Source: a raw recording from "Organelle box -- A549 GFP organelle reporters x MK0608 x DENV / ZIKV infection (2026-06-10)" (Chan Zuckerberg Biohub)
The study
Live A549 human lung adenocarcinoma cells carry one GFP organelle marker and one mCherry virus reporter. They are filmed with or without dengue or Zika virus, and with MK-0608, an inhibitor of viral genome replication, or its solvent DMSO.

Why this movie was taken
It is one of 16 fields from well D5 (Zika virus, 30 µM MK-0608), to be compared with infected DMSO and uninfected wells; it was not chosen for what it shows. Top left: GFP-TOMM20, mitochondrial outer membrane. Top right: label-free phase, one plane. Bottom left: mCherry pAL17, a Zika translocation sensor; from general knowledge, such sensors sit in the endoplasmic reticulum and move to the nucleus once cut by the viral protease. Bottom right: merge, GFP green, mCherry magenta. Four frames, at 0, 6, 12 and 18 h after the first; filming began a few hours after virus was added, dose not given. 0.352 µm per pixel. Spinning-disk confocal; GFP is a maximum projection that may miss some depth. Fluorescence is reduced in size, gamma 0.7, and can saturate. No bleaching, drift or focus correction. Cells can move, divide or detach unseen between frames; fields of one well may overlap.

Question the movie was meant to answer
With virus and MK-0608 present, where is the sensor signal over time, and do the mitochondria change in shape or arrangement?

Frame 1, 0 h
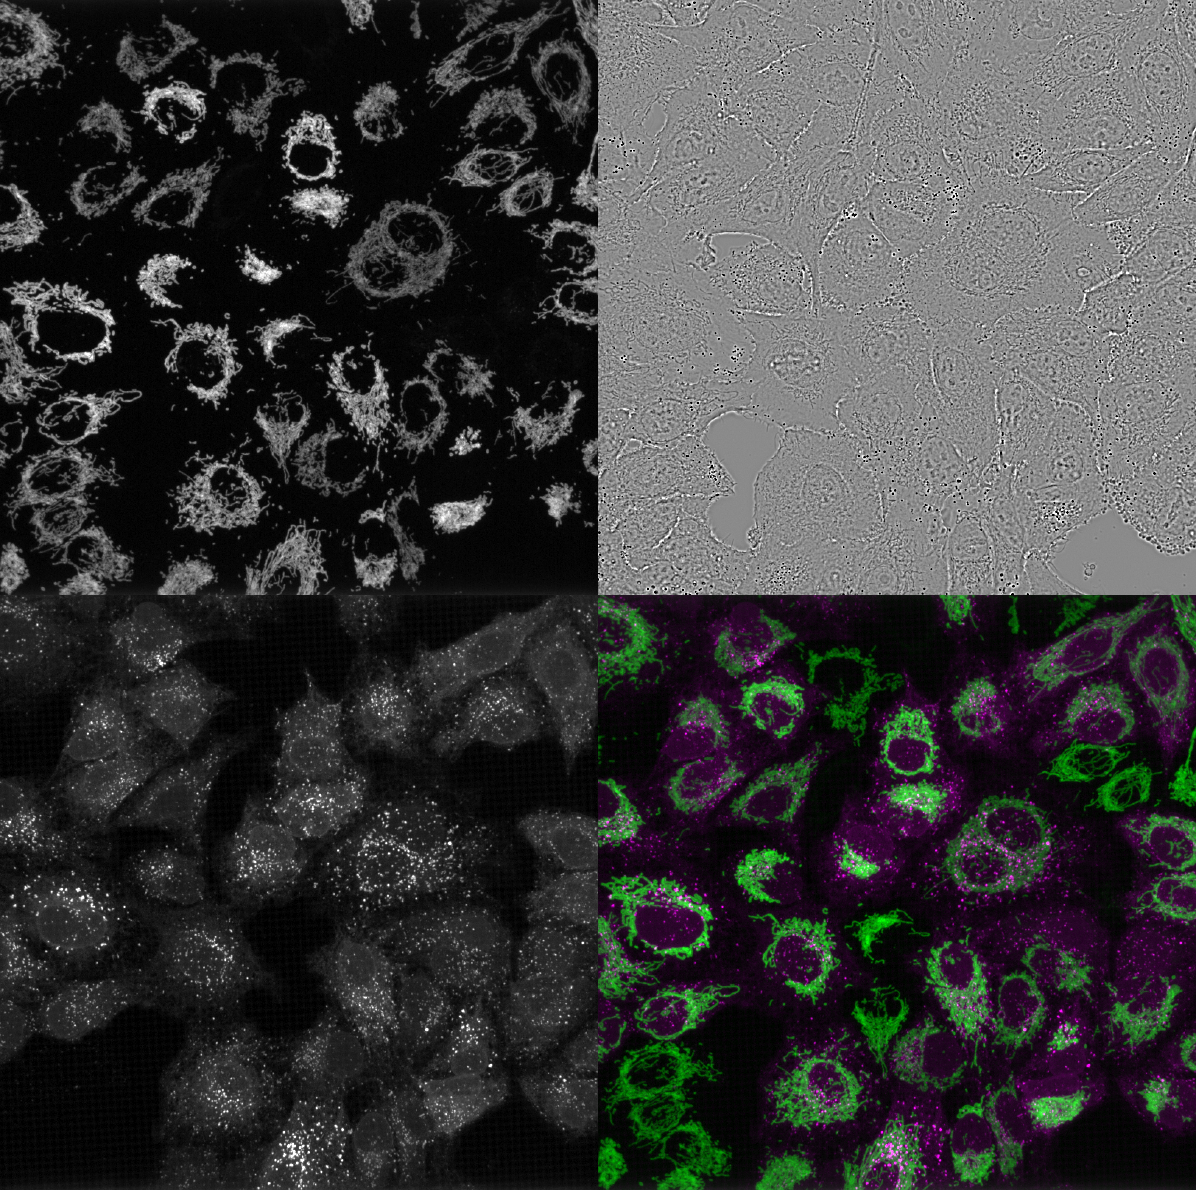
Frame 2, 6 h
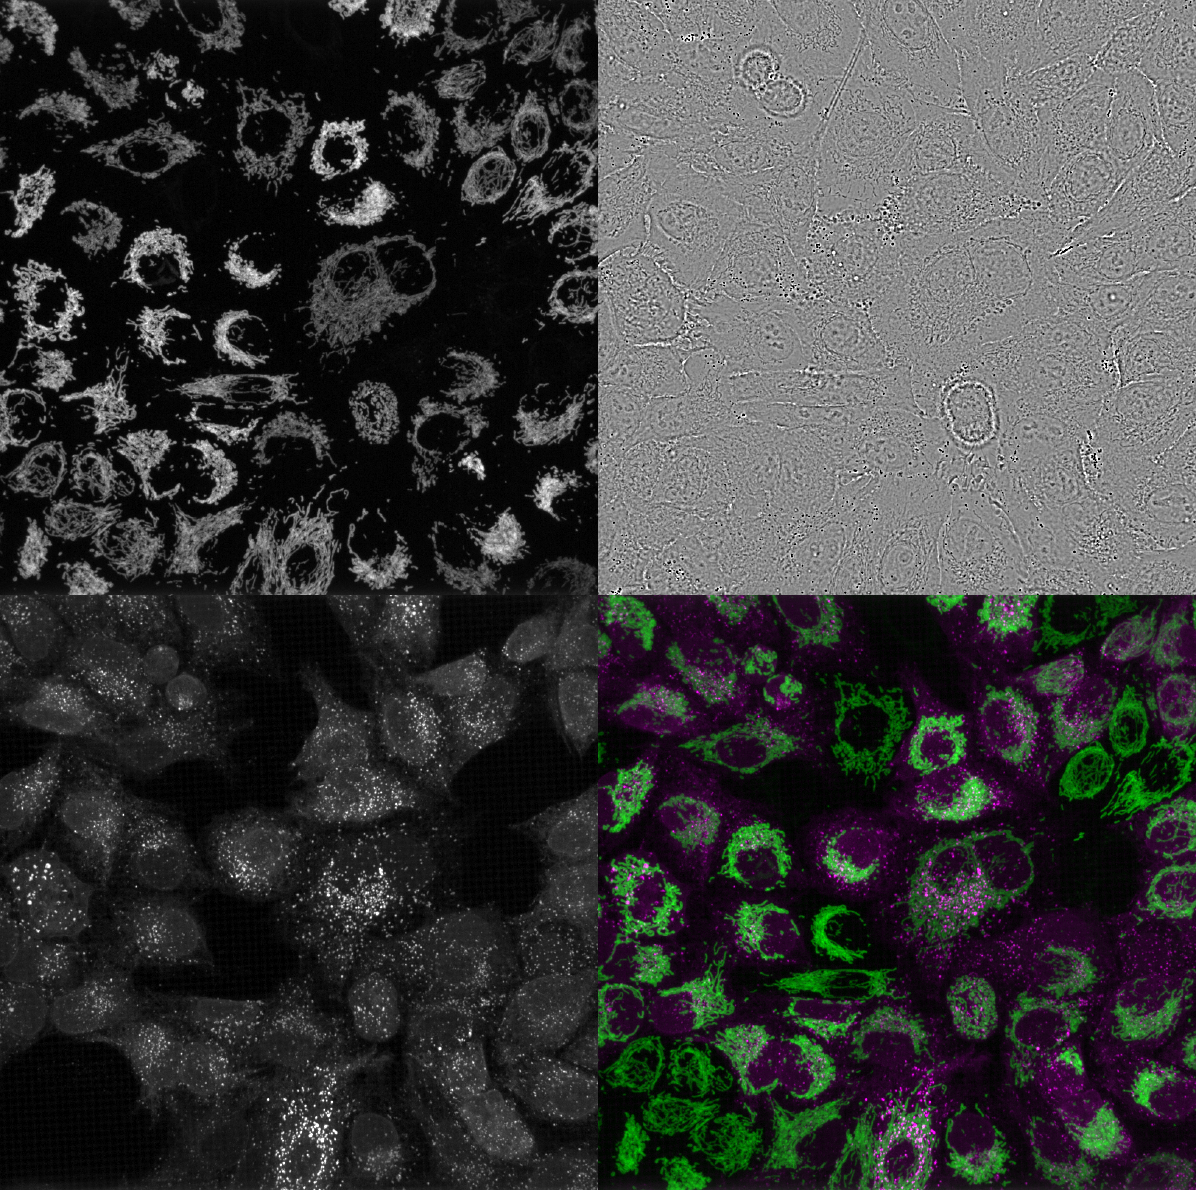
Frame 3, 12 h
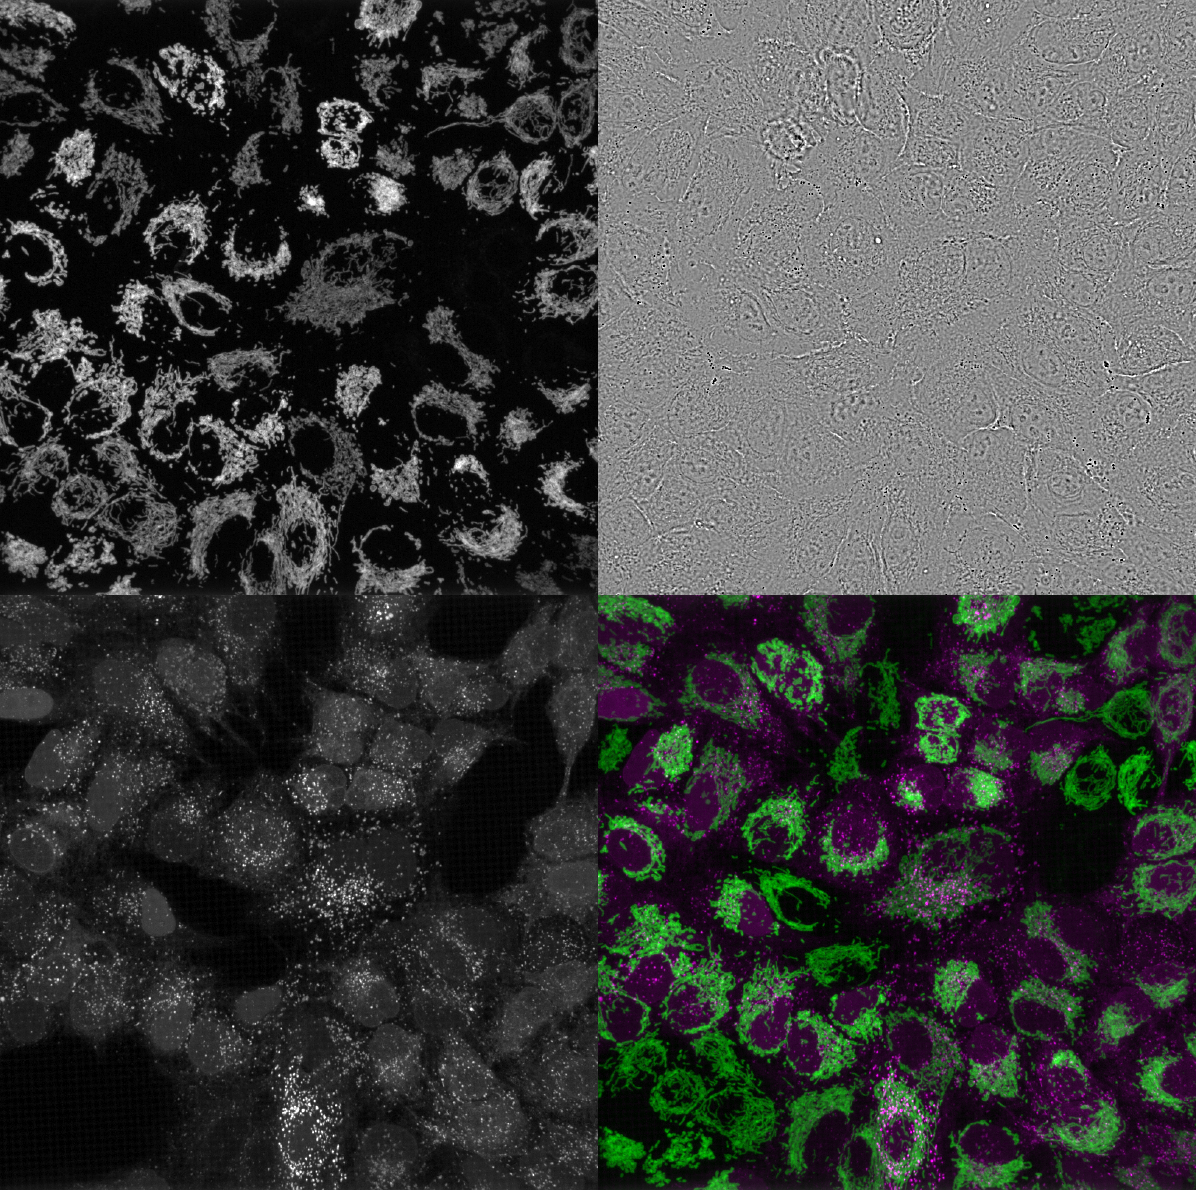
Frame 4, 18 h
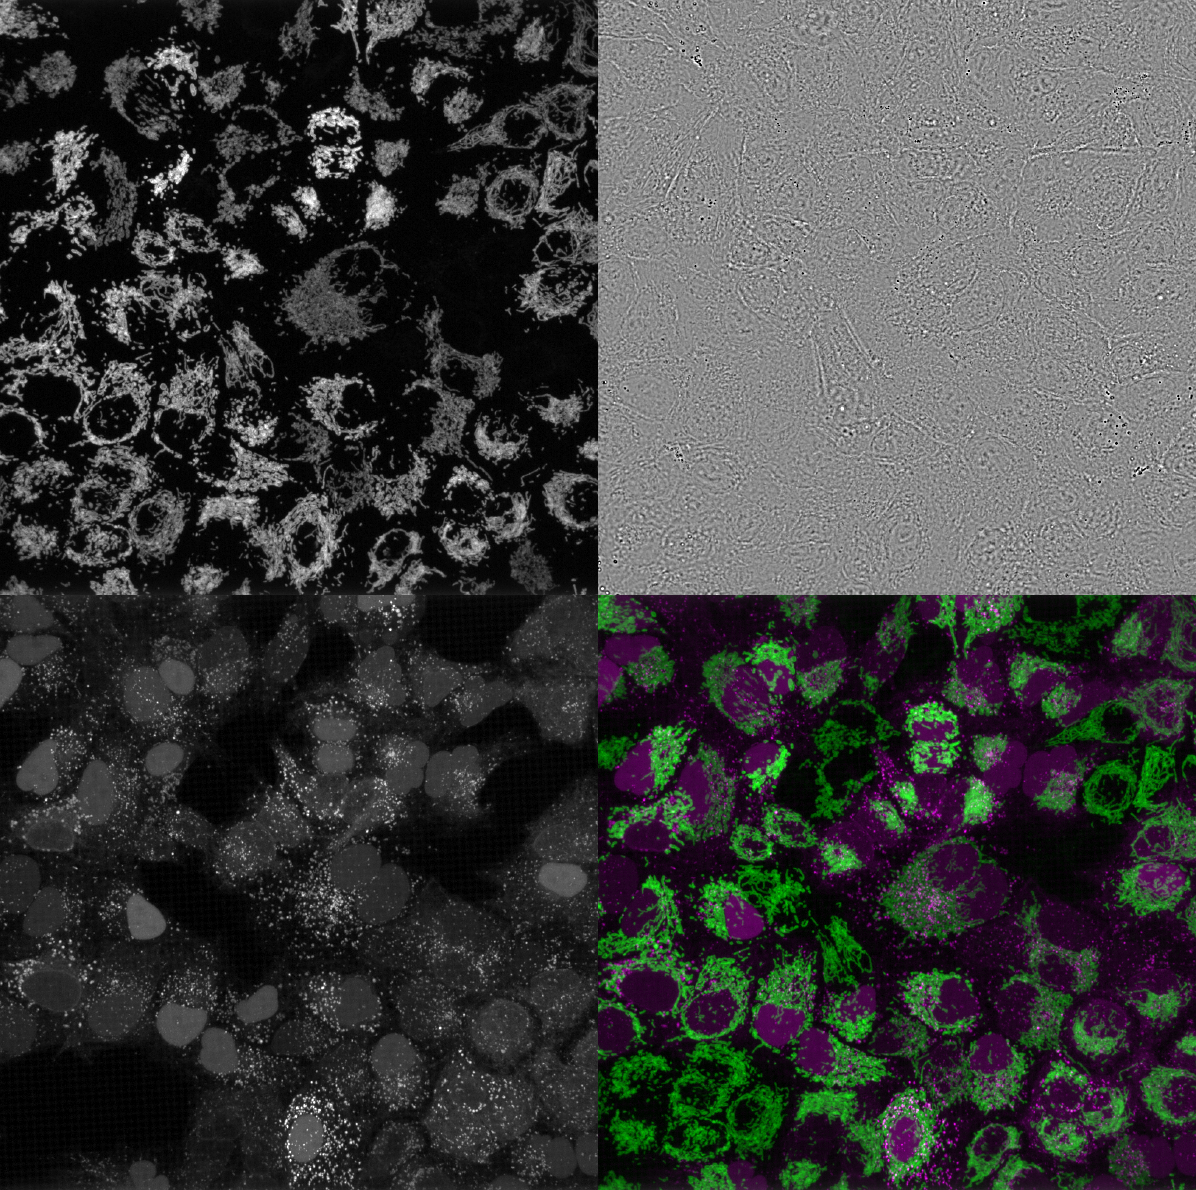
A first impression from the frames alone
Late, cell-by-cell nuclear sensor gain despite MK-0608, with dim neighbours. The frames show a few nuclei brighter than their cytoplasm at 12 h and many more at 18 h, while neighbouring sensor-positive cells stay dim. According to the notes, infected DMSO fields reached this state earlier and uninfected fields did not reach it. A late, uneven onset fits a delayed threshold crossing. Some cells may convert less of the prodrug to triphosphate, receive more incoming genomes or be infected later, so that protease accumulates only there. Partial inhibition would then appear as fewer and later responding cells rather than a uniformly weaker signal. With 6 h sampling, a switch cannot be told from a fast gradual rise.

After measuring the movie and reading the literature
Antiviral delays Zika sensor switching in cells
In one well of Zika-infected lung cells given a drug that blocks viral copying, the infection sensor still moved into the nucleus of some cells, but more than six hours later than in the one untreated infected well, and by graded amounts rather than as a clear split into responding and silent cells.

What cannot be tested comes first. Each condition is one well with unstated dose, so the drug cannot be separated from a weaker infection in well D5; and without an uncleavable sensor or NS3 stain, protease cleavage is assumed.

What is seen is clear. The sensor starts as haze and puncta, nuclei no brighter than cytoplasm. With virus and 30 µM MK-0608, smooth bright nuclei appear in a few flat cells at 12 h and many at 18 h, beside dim cells. A strict detector counted 0, 0, 2, 11 and 0, 0, 2, 12 in two treated fields; none in an uninfected field with drug; one small object in an uninfected DMSO field; and 0, 4, 26, 29 and 1, 4, 20, 18 in two infected DMSO fields. It misses many nuclei, unequally between frames, so hand-seeded nuclei were also measured. A nucleus/surround ratio above 2.5 was found in 34 of 89 treated nuclei at 18 h, 8 of 95 uninfected nuclei, and 41 of 78 untreated infected nuclei already at 6 h.

Of 11 cells matched by position from 12 to 18 h, chosen mostly because they responded, 10 gained nuclear signal, 1.3- to 2.5-fold. The surround fell in 8 of these, as transfer predicts, but rose in 2. Stable panel mean and little saturation argue against a display effect. If mCherry was projected, ratios would be blurred in every well alike.

Late onset is supported, by more than 6 h in these wells. The size is not: one measure gives 6-12 h, the other about 12 h or more. The 12 h step itself is small; the ratio did not differ between 6 and 12 h (p=0.66), only between 12 and 18 h (p=0.015).

The reader's split into responders and non-responders is not supported. None of ten frames clearly favoured two populations, although simulations would usually have found a two-fold separation. The treated distributions are right-skewed, so a uniform shift is not proved either. A pure delay is also doubtful: one treated field at 18 h resembled untreated 6 h, the other differed (p=0.049 and 0.022). Uneven drug phosphorylation is neither needed nor excluded.

Leaky inhibition fits best. In Vero cells the same compound had an EC50 near 10 µM and cut RNA 1.7 log10 at 22 µM, though 11 µM nearly abolished antigen. Similar sensors switch on 8-12 h after dengue infection, and uneven onset in A549 is known. What remains new is the per-cell timing under this drug, in one well: real, expected and of modest interest.

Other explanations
(a) Lower effective dose or later infection in well D5 than C5: about 15%. For: one well per condition, dose not given, C5 fields look sparser. Against: nothing measured. Untested; needs replicate wells.
(b) Protease from incoming genomes without replication: about 3%. Against: little at 0-6 h, rise at 12-18 h. Accumulation from input genomes is not strictly excluded.
(c) Toxicity, leakage, mitosis or density: under 2%. Against: uninfected+MK strict counts 0, 0, 0, 0. Mitotic and round cells do have diffuse signal and some are in the seeded ratios.
(d) Display, bleaching or focus: under 1%. GFP is a maximum projection, but the finding is in mCherry, whose projection is not stated; if projected, out-of-focus cytoplasm could lower ratios equally in all wells. Four 6 h frames hide onset times. Neither would make bright nuclei only in infected wells.
(e) Threshold switch, or uneven drug phosphorylation: cannot tell. Untreated cells at 6 h are also uneven, so drug-specific unevenness is not needed.
(f) Sensor expression sets nuclear brightness: partly against. Nuclear and surround signal correlate strongly in uninfected cells (Spearman 0.50-0.65), 0.39 (p=0.01) in D5_11 and 0.24 (p=0.12) in D5_4 at 18 h. I first quoted only D5_4. Expression contributes to raw brightness, less to the ratio.

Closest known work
Nearest: PMC4862633 (opened, passages). Same drug (7DMA) and virus; partial inhibition at these doses and RNA onset at 10-12 h. Differs: bulk assays, Vero cells, no live single-cell course. Left as new: only the per-cell timing of a sensor under the drug, in A549, from one well.
PMC9640912 (opened, passages): FlavER, an ER-anchored NLS reporter cut by flavivirus protease; dengue in U2OS, nuclear signal from about 8 h and rising; no polymerase inhibitor in the passages read.
PMC12336820 (opened, passages): same reporter family; nuclear signal from about 12 h, rising steadily; no polymerase inhibitor in the passages read.
PMC4697809 (opened, passages): dengue in single A549 cells, uneven onset and incomplete interferon protection; interferon, not a nucleoside.
PMC5826272 (abstract only): extreme cell-to-cell variation in Zika and dengue RNA; no drug.
No paper on single-cell sensor delay under MK-0608 was found in 10 searches.

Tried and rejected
First blob detector marked puncta clusters and whole cells, and gave 12-30 false bright objects per uninfected frame; rejected. Strict detector kept for specificity, but its recall varies from 3/21 to 9/14 in infected frames at 6-18 h and is 0 of 8 for uninfected seeds above 2.5, so 'equal undercount' is withdrawn. 'About 8-12 h later' is withdrawn. 'Matches untreated 6 h' failed in the second treated field. 'Little power for two populations' was wrong: simulated power 0.79-1.0; its false-positive rate was not simulated. The seeded ratio has a floor: 4 of 29 uninfected nuclei exceed 2, so 2.5 was used; jitter of ±4 px changed fractions by about 0.02. Seeds were unblinded and omit some nuclei. D5_2, D5_5 and the second uninfected fields were not opened. The last search was refused.

